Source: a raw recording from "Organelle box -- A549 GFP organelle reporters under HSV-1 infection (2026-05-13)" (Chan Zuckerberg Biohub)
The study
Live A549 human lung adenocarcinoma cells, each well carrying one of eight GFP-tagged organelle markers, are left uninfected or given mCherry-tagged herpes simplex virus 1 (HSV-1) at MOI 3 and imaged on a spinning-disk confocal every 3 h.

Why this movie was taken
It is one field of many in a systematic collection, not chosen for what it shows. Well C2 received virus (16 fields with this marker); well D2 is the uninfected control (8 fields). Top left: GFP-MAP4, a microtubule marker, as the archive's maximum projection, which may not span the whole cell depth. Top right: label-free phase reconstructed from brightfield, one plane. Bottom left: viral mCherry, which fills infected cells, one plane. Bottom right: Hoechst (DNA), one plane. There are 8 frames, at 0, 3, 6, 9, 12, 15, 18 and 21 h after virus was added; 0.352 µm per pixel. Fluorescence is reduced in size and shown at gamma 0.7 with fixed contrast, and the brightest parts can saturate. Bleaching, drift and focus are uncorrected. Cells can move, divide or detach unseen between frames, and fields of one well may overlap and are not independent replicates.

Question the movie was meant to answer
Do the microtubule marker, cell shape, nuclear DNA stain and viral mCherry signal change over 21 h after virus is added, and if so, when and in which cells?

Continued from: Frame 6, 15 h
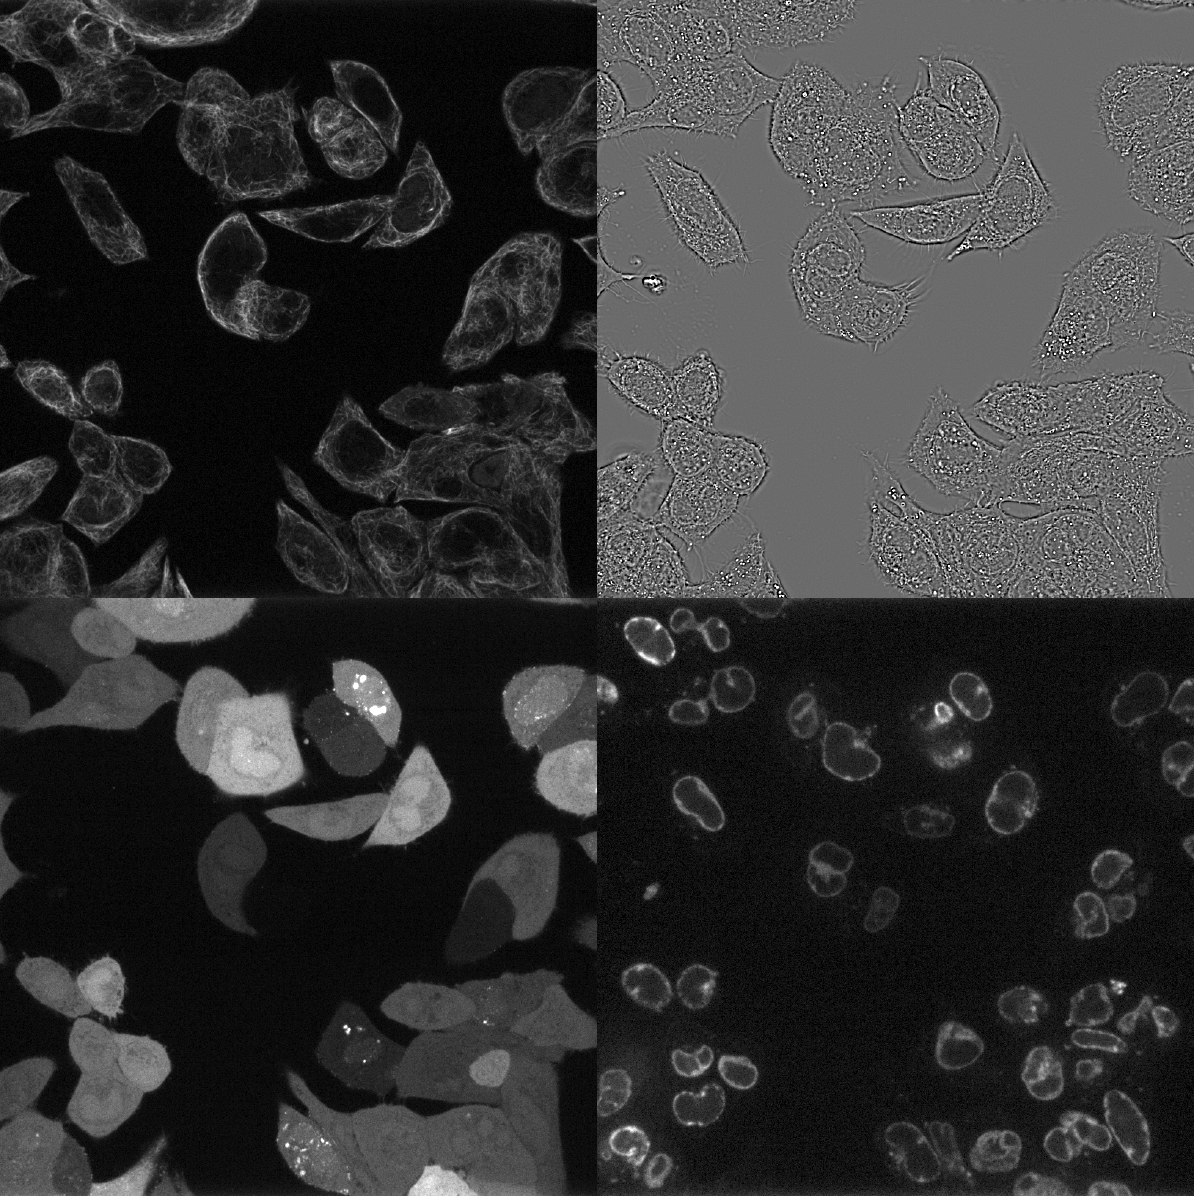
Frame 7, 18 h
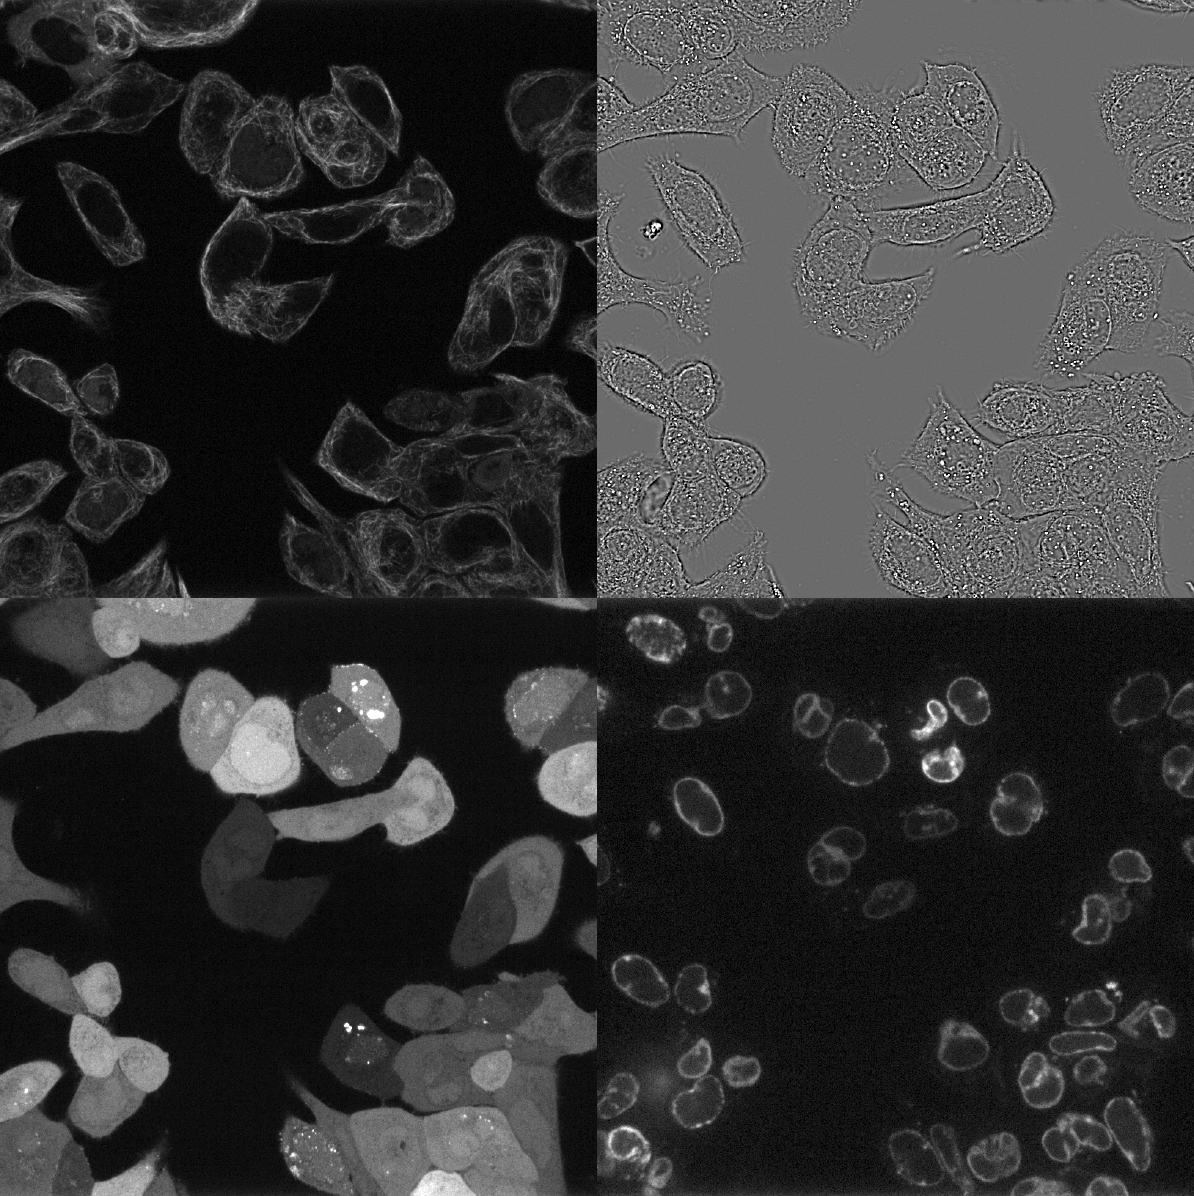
Viral replication appears to have taken over more of the upper-central nucleus. Its mCherry lobes now almost fill the nucleus, which has rounded and swollen by about a third in three hours (roughly 270 to 360 µm² in the imaged plane) inside a thin Hoechst rim, consistent with merging replication compartments. In other work HSV-1 nuclei also swell late, after the compartments merge (PMC6832731). The cell has narrowed, and its MAP4 filaments lie around the nucleus and along the edge. Its left neighbour is following, with new mCherry patches inside the nucleus.

A cell at the upper left takes a different course. Its MAP4 filaments have dissolved into an even haze that leaves the nucleus dark, and its chromatin rim has broken into bright spots. The microtubules there have probably come apart, or MAP4 has let go of them.

The two adjoining cells beside the crescent-shaped cell have doubled their mCherry, and their nuclei are compact and bright.

Below them, the mCherry-dark partner of the dim curved cell has spread and become faintly positive; it is still dimmer than its partner, so late expression of its own explains it. The tailed cell and its elongated neighbour have nearly matched in mCherry and lost their clear boundary, and MAP4 filaments now run through it, yet they keep separate nuclei. HSV-1 can fuse cells, so this pair is probably sharing cytoplasm, though overlap could look alike.

The elongated left cell still has its chromatin rim without mCherry.

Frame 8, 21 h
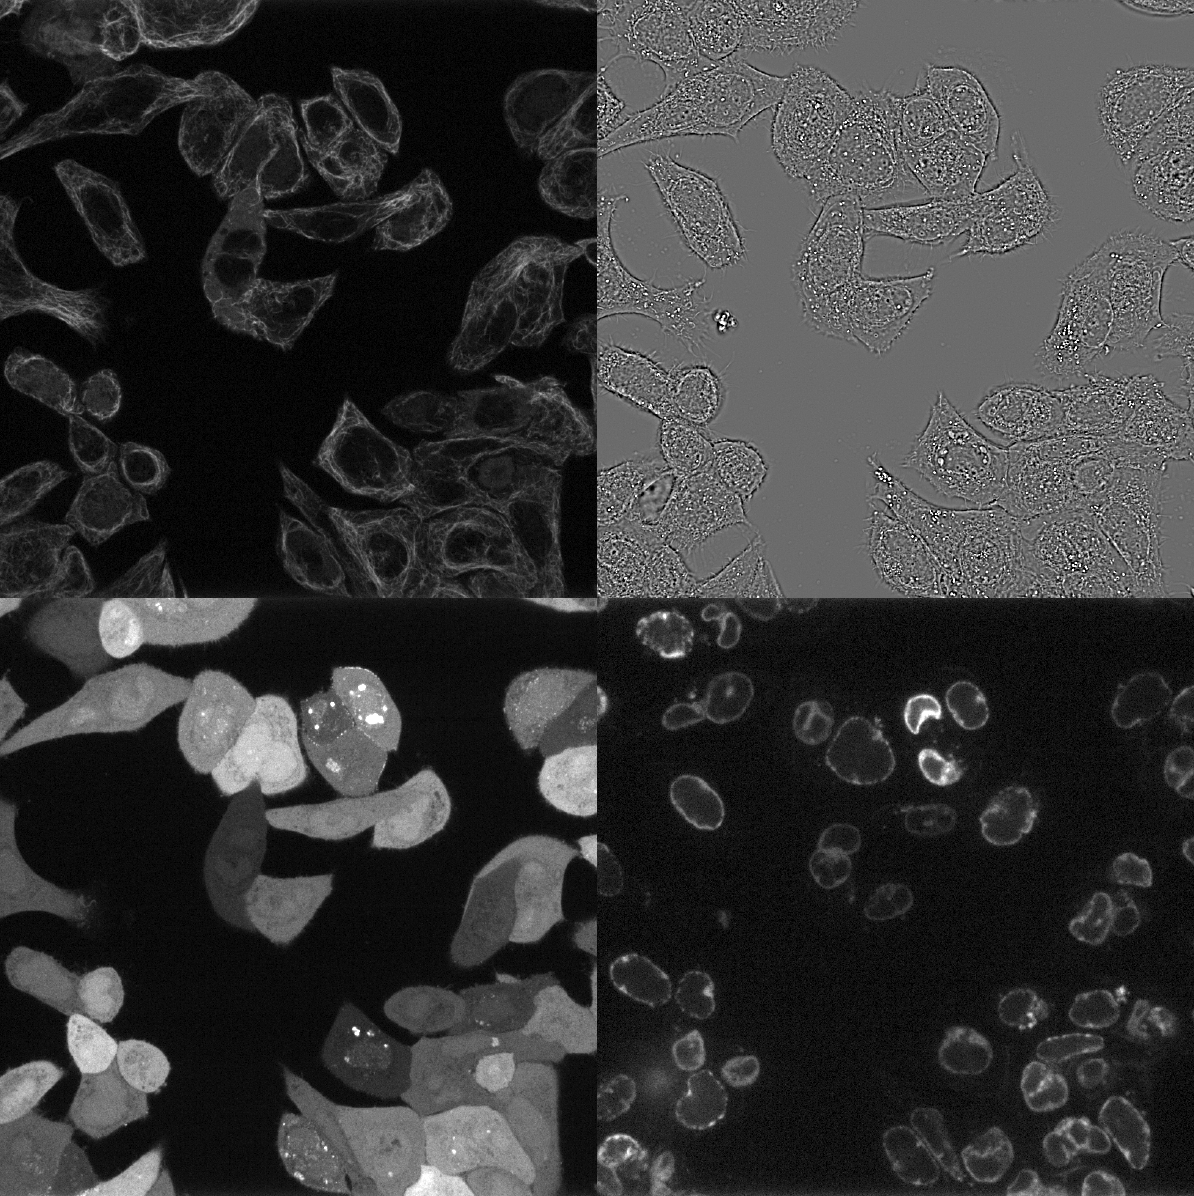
Infection is still advancing cell by cell. The lower cell of the curved pair has risen nearly fivefold in mCherry while its upper partner stays dim, with a sharp border between them, so the two do not share cytoplasm. The tailed cell and its neighbour still show continuous mCherry and filaments, as fused cells would.

The upper curved cell has instead lost its microtubule network: the edge bundles it had at 18 h are gone, and MAP4 fills its cytoplasm as an even haze around two dark nuclear lobes. The upper-left cell has gone the same way. The HSV-1 protein ICP0 dismantles microtubules in other cells (PMC2882321), which could explain this, but failing cells or release of MAP4 from intact tracks could look similar. Both cells are dim in mCherry, so filament loss does not simply follow the amount of reporter.

Most other cells keep filaments. A MAP4 bundle now crosses the upper-central nucleus, which remains swollen, and one small lower-left cell concentrates MAP4 in a perinuclear ring.

In the two adjoining cells beside the crescent-shaped cell, mCherry has risen, with larger puncta in the upper one. Its chromatin has packed into a bright crescent and the lower nucleus stays compact, which could be virus-driven displacement or condensation from stress. Both remain attached with MAP4 filaments, so death is not established.

The elongated left cell ends mCherry-dark with a chromatin rim. In uninfected wells at this age the cells have closed most gaps and keep filaments and textured chromatin, so retraction, rims and filament loss all go with exposure to virus.

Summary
HSV-1 uses the host's microtubule tracks to reach the nucleus, where it expresses genes and copies its DNA. At 0 h the A549 islands were cohesive, with dense MAP4 filaments and textured chromatin. One cell was in mitosis and had apparently divided by 3 h; no later mitosis was seen here, while uninfected fields kept showing them. By 6 h the islands were opening and a few cells expressed viral mCherry. Expression spread by 9 h, occupied most of the field by 12 h and was still rising in late starters at 21 h, so infection was asynchronous.

Chromatin moved to the nuclear rim in a few cells at 6–9 h and widely from 12 h. In the broad upper-central cell, mCherry lobes filled the nucleus from 12 to 18 h as it swelled from about 255 to 360 µm², probably by growth of replication compartments. Most cells kept microtubule filaments, sparser centrally and gathered along edges and around nuclei, but at least two lost them to a diffuse MAP4 haze by 18–21 h. Most visible cells stayed attached, so death was not the main outcome.

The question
Yes: all four readouts change, and the uninfected fields do not change the same way. mCherry shows a faint haze in one cell at 3 h, is clear in a few cells at 6 h and in most by 12 h, with a few dark cells left. MAP4-covered area fell from 64% to 50% by 9 h (75% to 54% in another infected field), but rose from 53–65% to 87–96% in three uninfected fields. Retraction began by 6 h, when most cells lacked mCherry, so it precedes the reporter. Rim-dominated nuclei reached 9 of 12 measured here at 21 h, against 14 of 381 control readings from 12 to 21 h. MAP4 brightness per cell area halved here and fell 7–13% in controls, so bleaching alone does not explain it; filament loss came at 18–21 h in single cells. Hoechst halved by 3 h here but changed little in controls. Infected and uninfected cells come from one well each, so a well difference cannot be excluded.

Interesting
1. The elongated left cell's rim begins at 9 h, is strong from 12 h, and its nucleus swells, yet mCherry never rises above background. No control nucleus measured from 12 to 21 h has so strong a rim, so a reporter-negative infection is the likeliest reading; stress remains possible. Stain for ICP4, ICP8 and viral DNA.

2. Two cells with dim mCherry, the upper-left cell by 18 h and the upper curved cell by 21 h, lose their MAP4 filaments, as do some cells in another infected field. ICP0 can dismantle microtubules (PMC2882321), but late cell failure or MAP4 release could do the same. I am confident of the change, not its cause. Stain tubulin and ICP0, and add a death marker.

3. Viral mCherry takes different forms: nuclear lobes in the upper-central cell, bright enlarging puncta in the crescent-shaped cell, and diffuse signal elsewhere. These may be different infection stages, or protein aggregates in some cells. I am confident of the patterns, not their identity. Image every few minutes, then stain for ICP8, capsids and aggregate markers.

4. The small lower-right cell not found at 9 h probably persisted: from 12 to 21 h a round, mCherry-bright body with a small nucleus sits nearby, within the outline of a dimmer cell. It could be engulfed (cell-in-cell) or overlapping, and its sharp border argues against fusion. Moderately sure it is the same cell; engulfment is a guess. Use z-stacks with membrane and lysosome markers.

